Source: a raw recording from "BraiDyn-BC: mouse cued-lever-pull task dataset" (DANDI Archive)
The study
25 water-restricted, head-fixed mice learned over 15 sessions to pull a lever with the right forelimb within 1 s of a tone and hold it for water, while the dorsal cortex was imaged. The collection relates cortex-wide activity to movement and learning; nobody chose this clip for what it shows.

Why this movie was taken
Training day 5, awake male VGluT1-Cre::Ai162 mouse VG1-GC#124 (56 of 122 trials rewarded). GCaMP6s in excitatory neurons reports population calcium, through intact skull. Olfactory bulbs top, visual cortex bottom, left hemisphere left. Left panel: blue-excited fluorescence, fixed contrast. Right: blue minus violet dF/F against each pixel's 25th percentile in this clip, -4.7% (black) to +19.7% (white); some vessel signal may remain. 199 frames, 0-59.4 s, 9 raw frames averaged each (about 0.3 s); scale not recorded. Tones: successful pull 22.2, 28.8 s; too short a pull 16.5 s; missed 3.9, 44.8, 57.9 s. Water: 23.0, 29.3 s. Main pulling: 5.9-6.9, 8.1-9.7, 17.1-18.4, 22.9-24.7, 29.3-29.8, 31.5-33.9, 35.6-36.8, 40.2-40.8, 45.9-46.7 s. Licks: 4.2-5.3, 16.9-18.0, 22.7-23.9, 29.4-31.0, 35.9-36.5, 39.8-40.5, 45.2-45.5, 58.2-58.7 s.

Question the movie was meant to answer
Where and when does cortical activity change, if at all, around tones, pulls, licks, water and body movement, and does it differ between trial outcomes?

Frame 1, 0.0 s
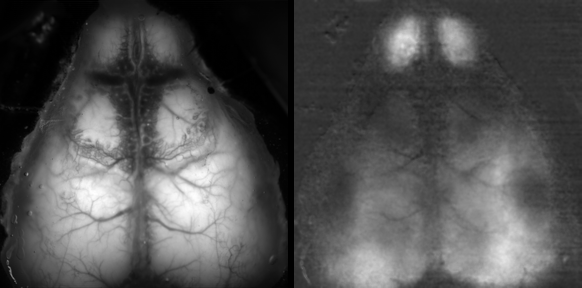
Excitatory neurons across both hemispheres of an awake mouse carry GCaMP6s, so the fluorescence follows their pooled calcium, a slow proxy for spiking that also includes signal from dendrites and axons near the surface. Through the intact skull we see the olfactory bulbs, then frontal and motor cortex, somatosensory cortex further back and to the side, retrosplenial cortex along the midline, and visual cortex at the rear. Blood in the midline sinus and surface veins absorbs light and makes the dark branches.

In this task, sound should reach cortex through the auditory pathway, motor areas should help drive the right forelimb, mainly from the left hemisphere, and touch, licking and water should feed back to sensory cortex. The test is whether these areas change around each event, and whether success matters, in a mouse still learning.

There is no tone or lick now, only a very brief lever movement at 0.2 s, and the cortex is already active. Both bulbs are well above their low baseline, probably through mitral and tufted cells driven by sniffing or odour. Posterior visual areas are also raised on both sides, more widely on the right, with a smaller patch in right lateral somatosensory cortex. Frontal motor cortex stays near baseline. The calcium probably began rising before the lever moved, with whisking, a posture change or arousal; one frame cannot separate them.

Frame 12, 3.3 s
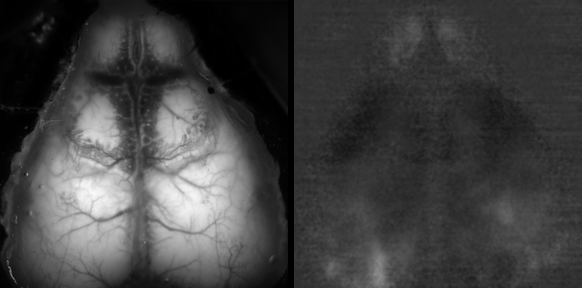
A wave of excitatory activity passes through the posterior cortex and ends before the first tone. It peaks at 0.3-0.6 s, just after the brief lever movement at 0.2 s, with calcium raised in visual, parietal, retrosplenial and medial somatosensory areas of both hemispheres, so the early right-sided bias was brief. Much of lateral frontal cortex takes little part. Lateral somatosensory signal is gone by 1.8 s and most visual signal by 2.1-2.4 s, suggesting that many neurons stopped firing together and calcium was then cleared. Body movement falls from 0.8 to 0.3 of the session average between the first and second two seconds, so the wave probably belongs to a movement or arousal state that was ending.

The olfactory bulbs stay high until about 2.1 s and fade later than cortex, so their drive, perhaps sniffing, is at least partly separate. Lateral frontal and somatosensory areas dip below baseline around 2.1 s, while weak paired patches appear in medial frontal cortex. The dip could be reduced firing or leftover blood signal. By 3.3 s only small posterior patches remain, leaving a mostly quiet cortex shortly before the tone at 3.9 s.

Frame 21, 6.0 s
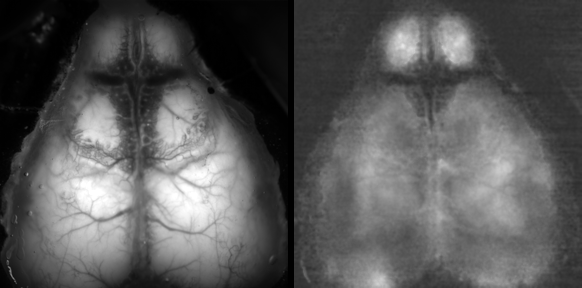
After the missed tone at 3.9 s, cortex moves from near its quietest state at 3.6 s into broad excitation on both sides, beginning during licking and before the lever pull. The first change, at 4.2 s, is not clearly neuronal: the midline sinus and its feeding veins brighten by 25-30% as licking starts, far more than the tissue. Blood leaving these veins would let more light through; in other mice, large draining veins lose blood at the onset of running [PMC11931294]. The signal peaks at 4.5 s and fades over the next second.

Tissue-wide calcium follows. By 4.8 s, paired far-lateral patches and frontal areas are raised, along with left posterior visual cortex. The lateral patches could be mouth-related somatosensory or auditory cortex; tone and licking are too close to separate. Somatosensory and parietal areas then strengthen.

The olfactory bulbs rise late, from 5.4 s, probably with sniffing. At 6.0 s, just after pulling begins, activity is bilateral and somewhat stronger on the right, so there is no left-dominated forelimb signal. Body movement is twice the session average, so arousal and orofacial or postural movement probably contribute most.

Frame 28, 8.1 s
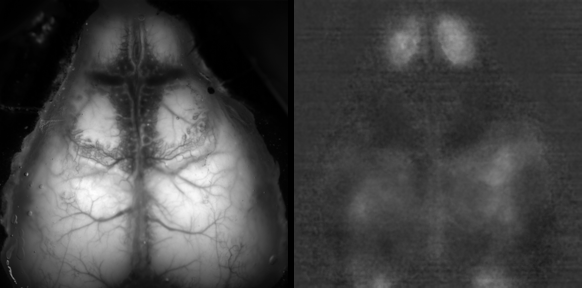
The broad excitation collapses while the first pull (5.9-6.9 s) is still under way, so the pull does not sustain it. Frontal motor cortex quiets first and most completely, falling near baseline on both sides by 7.2 s. The drop over about a second fits neurons firing less while calcium clears, though blood signal may deepen the frontal low.

Somatosensory activity outlasts it in separate patches. A right lateral patch persists to 8.1 s, while a more medial and posterior left patch stands out around 6.6-7.5 s, then fades, leaving a weaker focus farther to the side. The left patch could carry feedback from the right limb or trunk, but the longer-lasting right patch suggests whisker, face or postural input too. Small paired patches also remain in posterior visual cortex.

The olfactory bulbs stay high to about 7.5 s before weakening, again separately from cortex. As the next pull starts at 8.1 s, frontal cortex shows no preparatory rise.

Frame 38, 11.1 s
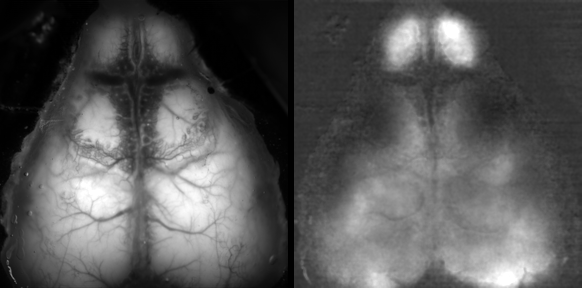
The second pull (8.1-9.7 s), made without a tone and with a single lick contact at 8.8 s, brings moderate somatosensory excitation on both sides, again stronger on the right. The right patch peaks near 9.0 s, then a posterior-lateral extension emerges by 9.6-10.2 s; the left patch is weaker and lateral frontal motor cortex rises only briefly, to 2-3% near 9.0 s. A right-forelimb pull alone should favour the left hemisphere, so whisker, trunk or postural input probably contributes. The midline sinus and veins brighten abruptly at 8.7 s and clear by 9.9 s. As at 4.2 s, this comes with licking, and 0.6 s after the pull began, so a loss of blood from the veins with licking or its accompanying body movement fits better than pulling itself.

The larger response follows the pull. Medial frontal cortex begins to rise at 10.5 s, and by 11.1 s calcium is high across retrosplenial, parietal and especially right visual cortex, while lateral frontal areas remain low. A brief lever movement at 11.0 s falls within this rise but after its start, and body movement is well above average, so a wider movement or arousal state is a likelier source than motor drive to the lever. The opening wave also came with a brief lever movement. The olfactory bulbs rise alongside, perhaps through renewed sniffing.

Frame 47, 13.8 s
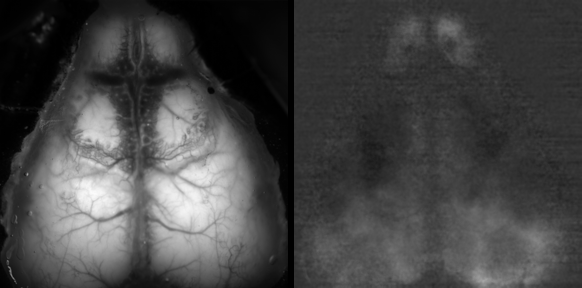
The posterior excitatory state lasts about two more seconds and then shuts down, with no tone or lick but with brief lever movements at 11.0 and 12.6 s. Somatosensory cortex becomes more structured within it: a left patch, probably limb or trunk territory, stands out by 11.7 s, within a second of the first lever movement, and a roughly matching right patch sharpens by 12.9 s. Right lateral visual cortex stays strongest, while lateral frontal motor cortex remains low. Grooming-like movement, a posture shift or whisking with arousal could produce this. A similar left patch appeared during the pull at 6.6-7.5 s, so feedback from the right limb could contribute both times, although these lever movements are very short for a response lasting two seconds.

The olfactory bulbs are highest at 11.7 s and stay near that level until about 12.9 s. They weaken by 13.2 s, then drop with cortex by 13.8 s, this time nearly together. Body movement falls from average to a tenth of average over the same seconds, supporting a shared behavioural state that ends. Falling this far in 0.6 s is fast for GCaMP6s, so a blood contribution is possible. Faint posterior activity remains, mostly on the right.

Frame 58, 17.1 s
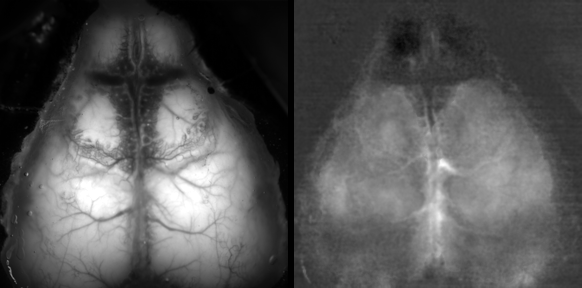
Before the tone, the cortex reverses its earlier pattern: somatosensory, visual and bulb calcium falls while lateral frontal cortex activates. The mouse is nearly motionless, at a tenth of its average body movement. At 14.4 s the bulbs and both somatosensory areas are at or near the display floor, yet paired frontal patches rise and broaden by 15.0 s, with no tone, pull or lick. Reduced sniffing and bodily input could explain the lows, perhaps deepened by blood inflow after the previous active state. In other mice, anterior lateral frontal cortex fluctuates most during quiet rest [PMC10592480], so the frontal rise is probably a rest state; expectation or small jaw movement remains possible. It weakens by 15.6 s, while a small right parietal or trunk-area patch briefly appears.

Paired far-lateral patches, resembling those at 4.8 s, climb from about 15.6 s, nearly a second before the tone (16.5 s), and are already clear on both sides when it sounds. They therefore cannot be read as an auditory response, though sound could add to them; whisker or mouth movement is also possible.

From 16.8 s, as licking starts (16.9 s), the sinus and veins brighten again, and at 17.1 s, as pulling begins, calcium appears raised broadly in both hemispheres. Part of this is probably blood leaving the tissue and veins.

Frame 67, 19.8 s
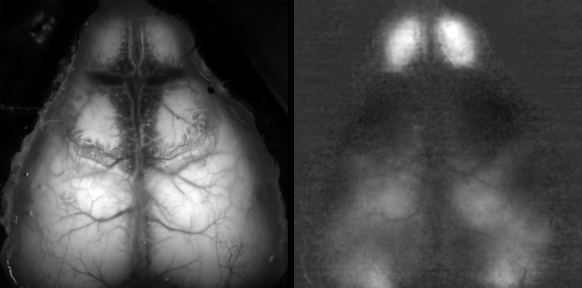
The cortex shifts from a frontal-plus-somatosensory state during licking and pulling to a posterior-plus-bulb state once both stop, although body movement stays high (1.8 times average at 18-20 s). Calcium stays raised in both hemispheres through 18.0 s, with no left-forelimb dominance. Frontal cortex fades from 18.6 s and lies near its floor by 19.8 s, while the animal is still moving. It rose only slightly in the pull at 8.1-9.7 s, with its single lick, so neither pulling nor body movement alone seems enough to hold it up; licking or expectation may matter more. The sinus and vein signal peaks at 17.4 s and is gone by 18.6 s, so a loss of venous blood probably inflates the early part.

A right medial somatosensory or parietal patch with a lateral extension stands out from 18.6 s, and the left joins more weakly. Paired posterior visual patches then strengthen, the left leading. Continuing trunk, limb or whisker movement could feed these areas.

The bulbs stay low until 17.4 s, begin rising at 18.0 s and are near maximal by 19.8 s. They also rose just after licking at 5.4 s, so sniffing may resume as licking ends. This pull earned no water, so the later state is not a response to reward delivery.

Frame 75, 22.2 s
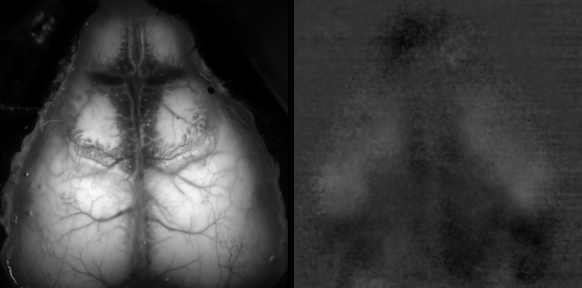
The cortex leaves its posterior-plus-bulb state and, just before the next tone, switches toward lateral frontal and far-lateral activity. Posterior and bulb calcium remains high at 20.1 s, then falls steeply and is nearly gone from cortex by 21.0-21.3 s. Frontal cortex recovers from its low over the same second. Body movement drops from 1.8 to 0.4 of average as this happens, with no pull or lick, so a bout of body movement, with any sniffing and arousal that went with it, has ended. The left bulb drops faster and ends well below the right, which could reflect unequal nasal airflow or blood signal.

By 21.9 s paired lateral frontal and far-lateral patches appear, strengthening by 22.2 s as the tone begins and visual cortex goes low. A similar reversal, also in a still mouse, preceded the 16.5 s tone, so it does not by itself predict success. Because the far-lateral patches again start before the tone, a quiet waiting state, expectation or small jaw or whisker movement fits better than a response to sound.

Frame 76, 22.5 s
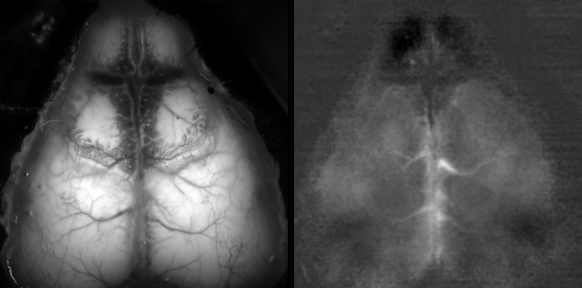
About 0.3-0.6 s after the tone, the mouse's body probably begins to move, but the largest signal comes from blood vessels rather than neurons. It follows the midline sinus and its side veins, strongest where a right vein joins the sinus, which brighten by more than 20% while tissue gains about 5%. Blood carries no GCaMP6s, so blood has probably left these veins, letting more light through, and the violet correction has not removed it. In other mice, large draining veins lose blood at movement onset [PMC11931294]. The same happened at each earlier lick onset (4.2, 8.8 and 16.9 s), and the first lick (22.7 s) falls within this averaged frame, before the main pull (22.9 s). Licking, bracing or a startle to the tone could cause it.

Behind it, the tissue signal rises modestly across both hemispheres, filling in medial areas so the frontal patches stand out less. Some of this may be neuronal, but left forelimb motor cortex does not dominate. Lateral visual patches stay low and the bulbs remain below baseline, the left lowest, suggesting that sniffing is still reduced. Water has not arrived, so none of this is a reward response.

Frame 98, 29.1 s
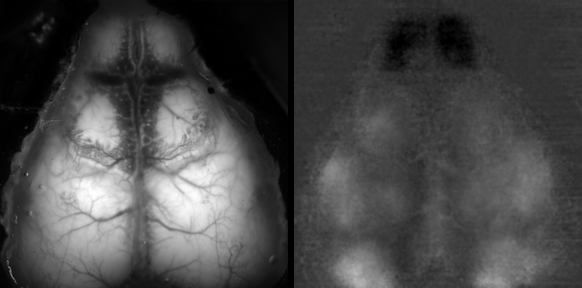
The rewarded pull evokes broad excitation on both sides that narrows to a right-dominated somatosensory focus, much like the unrewarded pull at 17.1 s, so no pattern specific to reward stands out. By 23.7 s the vessel signal has mostly cleared, leaving paired medial somatosensory patches and a right lateral one. The right medial focus peaks at 24.6-24.9 s as pulling ends; by 25.8 s frontal cortex is near its floor. Bodily feedback probably contributes, but a right-limb pull alone would not favour the right hemisphere.

The bulbs are already raised to about 7% at 23.7 s, during licking, so sniffing need not wait for licking to stop, but they double to about 15% by 24.9 s, once it has. They outlast cortex, then fall to the floor by 28.5-29.1 s as the mouse grows still.

Paired visual patches strengthen from 27.3 s. Far-lateral patches and a weaker frontal pair follow from 27.9 s, both left-led well before the tone at 28.8 s, and keep climbing through it without a clear step. The left frontal patch is the clearest of the frontal pair by 29.1 s. It could include forelimb preparation, but its start before the cue makes a quiet waiting state, expectation or orofacial movement at least as likely.

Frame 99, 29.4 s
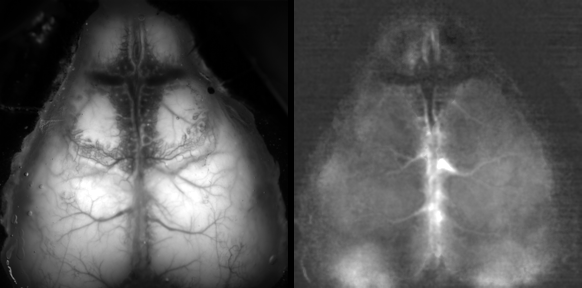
As the rewarded pull, water and licking arrive almost together, the strongest change is again in the midline sinus and its side veins, which brighten by over 30%, most where a right vein joins the sinus. Blood leaving the veins, rather than neuronal calcium, best explains this. At 22.5 s it was strong 0.3-0.6 s after the tone and with the first lick; here it is only just starting at that delay and becomes strong as pulling and licking begin (29.3-29.4 s). That favours movement onset over a startle to the tone, and its earlier appearance without water argues against a reward response.

Tissue signal rises in both hemispheres, most strongly nearer the midline and in somatosensory cortex. The left frontal patch rises too, but no more than its right partner and surroundings, so it loses its prominence. This weakens its reading as a forelimb command, although averaging and the blood signal could hide one. Paired visual patches stay raised, unlike at 22.5 s, so visual state differs between the two successes.

The bulbs jump from their floor on both sides, perhaps with renewed sniffing, but so abruptly that blood probably contributes.

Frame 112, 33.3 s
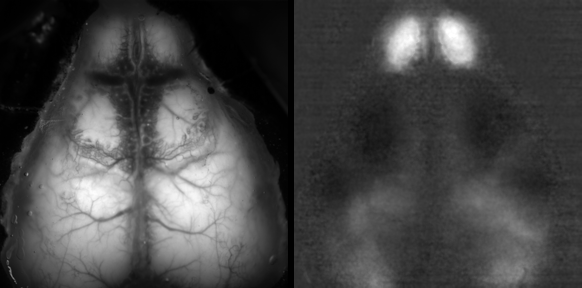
As the blood-related signal clears (mostly by 30.6 s), somatosensory excitation takes over and shifts within each hemisphere. A right lateral focus leads at 30.0 s, during licking after reward. By 31.2 s, activity has moved to paired patches nearer the midline and further back, and at 32.1 s, in the next, lick-free pull, the right one dominates. The shift could reflect orofacial input giving way to limb or trunk feedback, though right dominance again argues against right-forelimb input alone. These patches then weaken into posterior bands while pulling continues.

The veins brighten again as this lick-free pull starts (31.5 s), but only about a third as strongly as at the licking onset, so pulling by itself seems a weaker trigger for the blood shift.

Visual activity fades by 31.2 s, then partly returns. Lateral frontal cortex sinks to its floor on both sides by 33.3 s, mid-pull, so sustained pulling again occurs without visible frontal excitation; blood may deepen this low.

The bulbs are weak again at 30.0 s, so their apparent jump at 29.4 s was probably mostly blood. Their true rise starts by 30.6 s, during licking, and nears maximum by 32.7-33.0 s, perhaps with sniffing.

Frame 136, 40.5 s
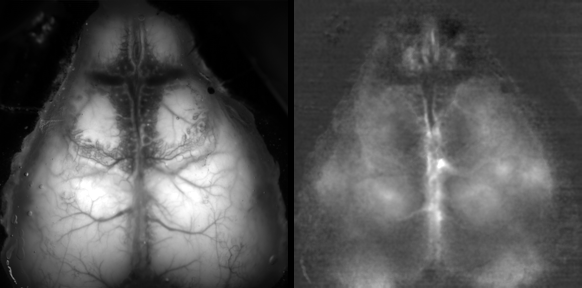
Two bouts of licking and pulling, with no tone or water, each bring broad excitation on both sides, so neither cue nor reward is needed for this response. Lateral somatosensory cortex sinks to its floor by 33.9 s, as the lick-free pull ends, and stays there past 34.5 s. Paired frontal patches then emerge at 34.8-35.4 s in a quiet mouse, before the pull (35.6 s) and the licks (35.9 s). At 35.7 s a left medial and a right lateral somatosensory patch join them. By 36.9 s activity has spread to lateral visual cortex, strongest on the right, and by 38.1 s it has mostly collapsed. The second bout restores somatosensory, frontal and visual activity by 40.5 s.

Frontal cortex is raised here but was low through most of the pulling at 8.1-9.7 and 31.5-33.9 s, so forelimb drive explains it poorly. Its start before any lick means that licking is not its only source; preparation or the quiet state itself is possible. The sinus and veins flare in both bouts, at 36.0 and most strongly at 39.9 s, each time as licking starts, so loss of venous blood inflates the onset.

The bulbs fall from high to their floor between 34.5 and 35.4 s. After the first bout they recover only to about 5%, at 37.5 s, and lose it by 38.1 s; a strong rise does not always follow licking. At 39.3 s the right bulb is lower, reversing the asymmetry at 22.2 s.

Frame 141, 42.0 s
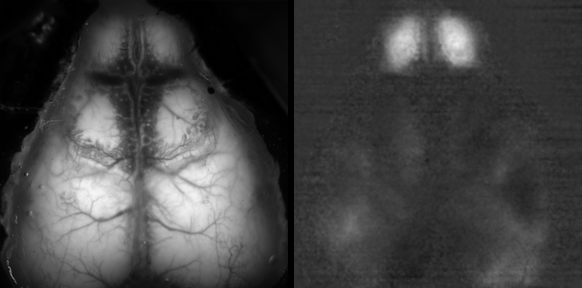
The olfactory bulbs switch on as cortex shuts down after the short bout of licking and pulling, so the two are again driven separately. The vessel signal fades first, about halved by 40.8 s and gone by 41.1 s, yet the tissue signal is still broad in both hemispheres at 41.1 s. That part is therefore probably real calcium, not just a blood effect.

Frontal cortex then fades, back to baseline by 42.0 s. Somatosensory patches outlast it, including a right lateral focus, as after the earlier pulls; lingering bodily feedback and slow calcium clearance both fit. By 42.0 s a left posterior-lateral patch, a faint left medial frontal strip and weak right visual activity remain, while right lateral somatosensory cortex dips locally, through less firing or incoming blood.

Both bulbs climb from 41.1 s to high levels by 42.0 s, probably as sniffing resumes after licking ends at 40.5 s. Their smooth growth without vessel signal favours neuronal activity. No reward came, so water is not needed for this.

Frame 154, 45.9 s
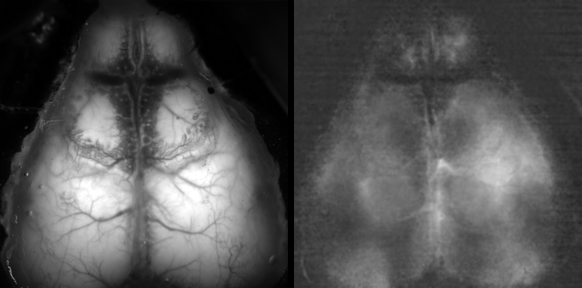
Before the tone, somatosensory cortex falls to its floor on both sides while the strip along the midline is spared. The low spreads from 42.6 s and persists at 43.8 s, when posterior visual areas darken too. Reduced firing after movement is likely, and delayed blood inflow following the previous active state could deepen it. The bulbs fade from 42.9 s, the left faster, as before the 22.2 s tone. By 44.7 s somatosensory cortex is recovering, with weak paired medial patches but no strong lateral frontal rise.

A right lateral somatosensory patch separates from the left at 44.7-45.0 s, as the tone sounds (44.8 s) and before the first lick (45.2 s). The sinus and vein signal starts within the frame holding that lick and peaks at 45.3 s, before the main pull, as at every earlier lick onset. As it fades, the right focus strengthens to 45.9 s, with a weaker left patch and paired visual activity. Because it starts before licking and the logged pull, whisker, postural or early orofacial input fits better than forelimb feedback. Pulling begins about 1.1 s after the tone, so this miss was probably a late response: cortex still engages, much as around successful pulls.

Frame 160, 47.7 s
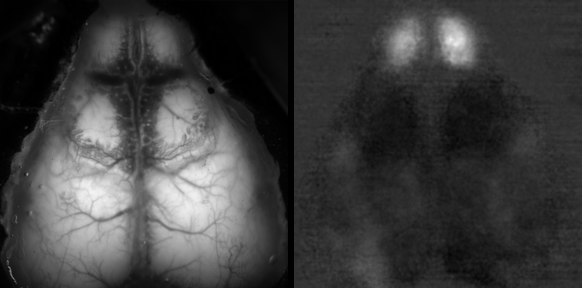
As the pull after the missed tone ends, the cortex shuts down in its familiar order while the olfactory bulbs switch on. The sinus and vein signal is weak at 46.2 s and gone by 46.5 s, yet the right lateral somatosensory focus stays strong and a broader left patch fills in, so both are probably real calcium. The right focus still leads, again arguing against right-forelimb feedback alone.

Frontal cortex is already fading by 46.5 s, before pulling stops, and sinks to its floor by 47.7 s. Somatosensory and visual calcium outlasts it but collapses mainly from 47.1 s, leaving a faint left posterior patch; blood inflow may deepen the lows.

Both bulbs rise sharply at 46.5 s, about 1 s after licking, peak around 47.1-47.4 s, then begin to weaken. Renewed sniffing is likely, with no vessel signal to explain it. Similar sequences followed rewarded and uncued pulls, so this one does not distinguish a miss.

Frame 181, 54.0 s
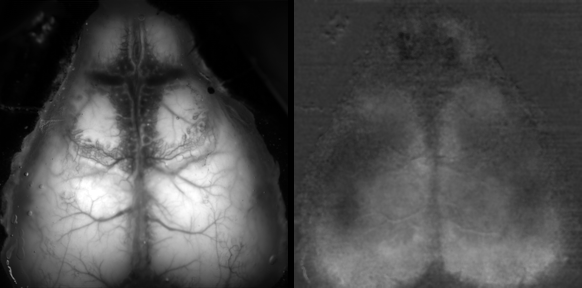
With no tone or lick, and with body movement at a third to half of average, the cortex settles into a frontal state and then switches to a posterior one. The lever still moves briefly at 50.0-50.3 and 53.7-54.2 s. As the bulbs fall to their floor by 49.5 s, paired lateral frontal patches rise from 48.6-48.9 s, before the first of these movements, while somatosensory and lateral visual areas go dark. From 50.7 s this activity extends into far-lateral cortex, more strongly on the right. The same pattern preceded the tones at 16.5 and 22.2 s, but the next tone is now about 8 s away, so a recurring quiet state fits better than cue expectation; in other mice, anterior lateral frontal cortex is most variable at rest [PMC10592480].

At 52.8 s the frontal patches fade and retrosplenial strips rise beside the midline, while a right parietal or trunk-area low persists. By 54.0 s excitation covers visual, retrosplenial, parietal and medial frontal cortex on both sides, sparing lateral somatosensory cortex. It begins nearly a second before the second lever movement and strengthens with it, so an arousal shift that includes that movement is probable. The sinus stays dark, favouring neuronal calcium, though thin vessel edges suggest slight movement. Unlike at 11.1 s, the bulbs are low, back at their floor by 53.4 s after brief rises at 50.4 and 52.5 s, so this posterior state does not require strong bulb activity.

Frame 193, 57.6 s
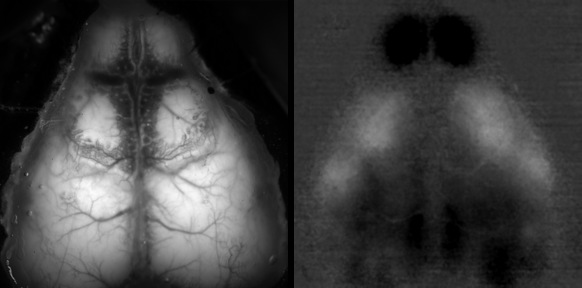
The cortex switches from its posterior state back to the lateral frontal state before the 57.9 s tone, with no pull or lick after a brief lever movement ends at 54.2 s. Visual excitation first intensifies at 54.3-54.6 s, left-led, while lateral somatosensory and frontal areas darken. By 55.8 s visual cortex has mostly quieted, and a compact left medial somatosensory or parietal focus, which emerged at 55.2 s, peaks near 10% with only a faint right counterpart, before fading by 57.0 s. Small movement of the right hindlimb, forelimb or trunk could drive it, but it starts about a second after the lever stopped, and spontaneous activity is possible.

Paired frontal patches emerge at 55.2 s, extend far-laterally, and become strongest by 57.6 s. Their start over 2 s before the tone rules out a sound response, and there is no licking, so licking is not needed for frontal activity; a quiet waiting state or small jaw movement remains plausible.

The bulbs waver weakly, then plunge to their floor between 57.0 and 57.6 s as retrosplenial strips also reach theirs. Reduced firing, perhaps with a sniffing pause, is likely, but blood inflow may deepen so fast a drop.

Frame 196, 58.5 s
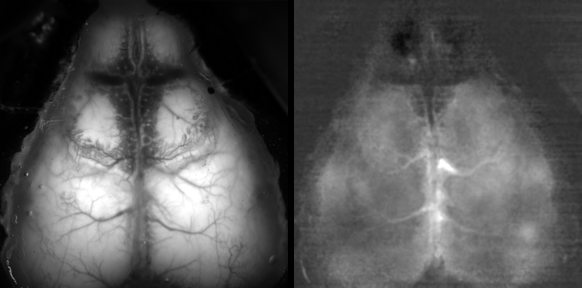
The mouse answers the missed tone with licking, no lever pull having been logged yet, and cortex again enters the broad bilateral state seen around pulls, so a pull is not required to start it. The first change is neuronal-looking: in the frame containing the tone (57.9 s) a compact right posterior-lateral focus steps up by about 5% while the sinus is still dark, and it lasts to 58.5 s. Auditory or neighbouring lateral visual cortex could be responding to the sound, but the matching left site stays flat and none of the five earlier tones gave such a step here, so a coincidental local event is likelier.

The lateral frontal patches weaken slightly at 57.9 s. By 58.2 s, as licking starts, the sinus and side veins flare, and tissue signal rises through frontal, far-lateral and then somatosensory cortex. Loss of blood from the veins inflates this, so how much is calcium is uncertain. Each earlier lick onset brought the same flare, so licking or the bracing that goes with it is a sufficient trigger; startle to the tone remains possible.

The bulbs leave their floor just as abruptly, the left remaining lower, probably partly from the same blood effect.

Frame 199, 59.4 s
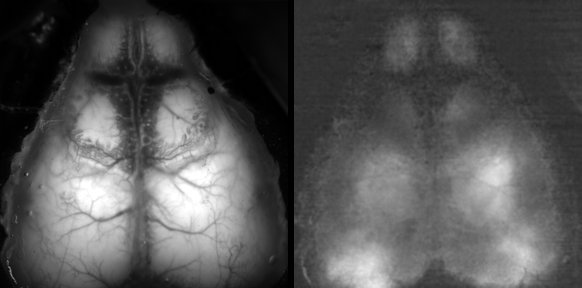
The cortex again moves from broad excitation to somatosensory and visual foci, after licking and into a pull that begins at 59.1 s. The right lateral somatosensory focus emerges at 58.8 s, before that pull, and holds to 59.4 s as the vessel signal clears, while the left stays weaker and broader, so calcium is the likely source. Because this right-led pattern starts before the lever moves, orofacial, whisker or postural feedback explains its onset better than forelimb feedback, though the pull may help sustain it.

Visual cortex brightens on both sides from 58.8 s, left-led. The earlier compact right focus merges into this activity, which makes lateral visual cortex likelier than auditory. Frontal cortex fades as pulling proceeds, leaving weak medial patches.

Both bulbs switch on only at 59.4 s, about 0.7 s after licking, probably with sniffing.

Across the clip, movement and spontaneous state changes explain activity better than tone or water; these few trials show no clear outcome-specific pattern.

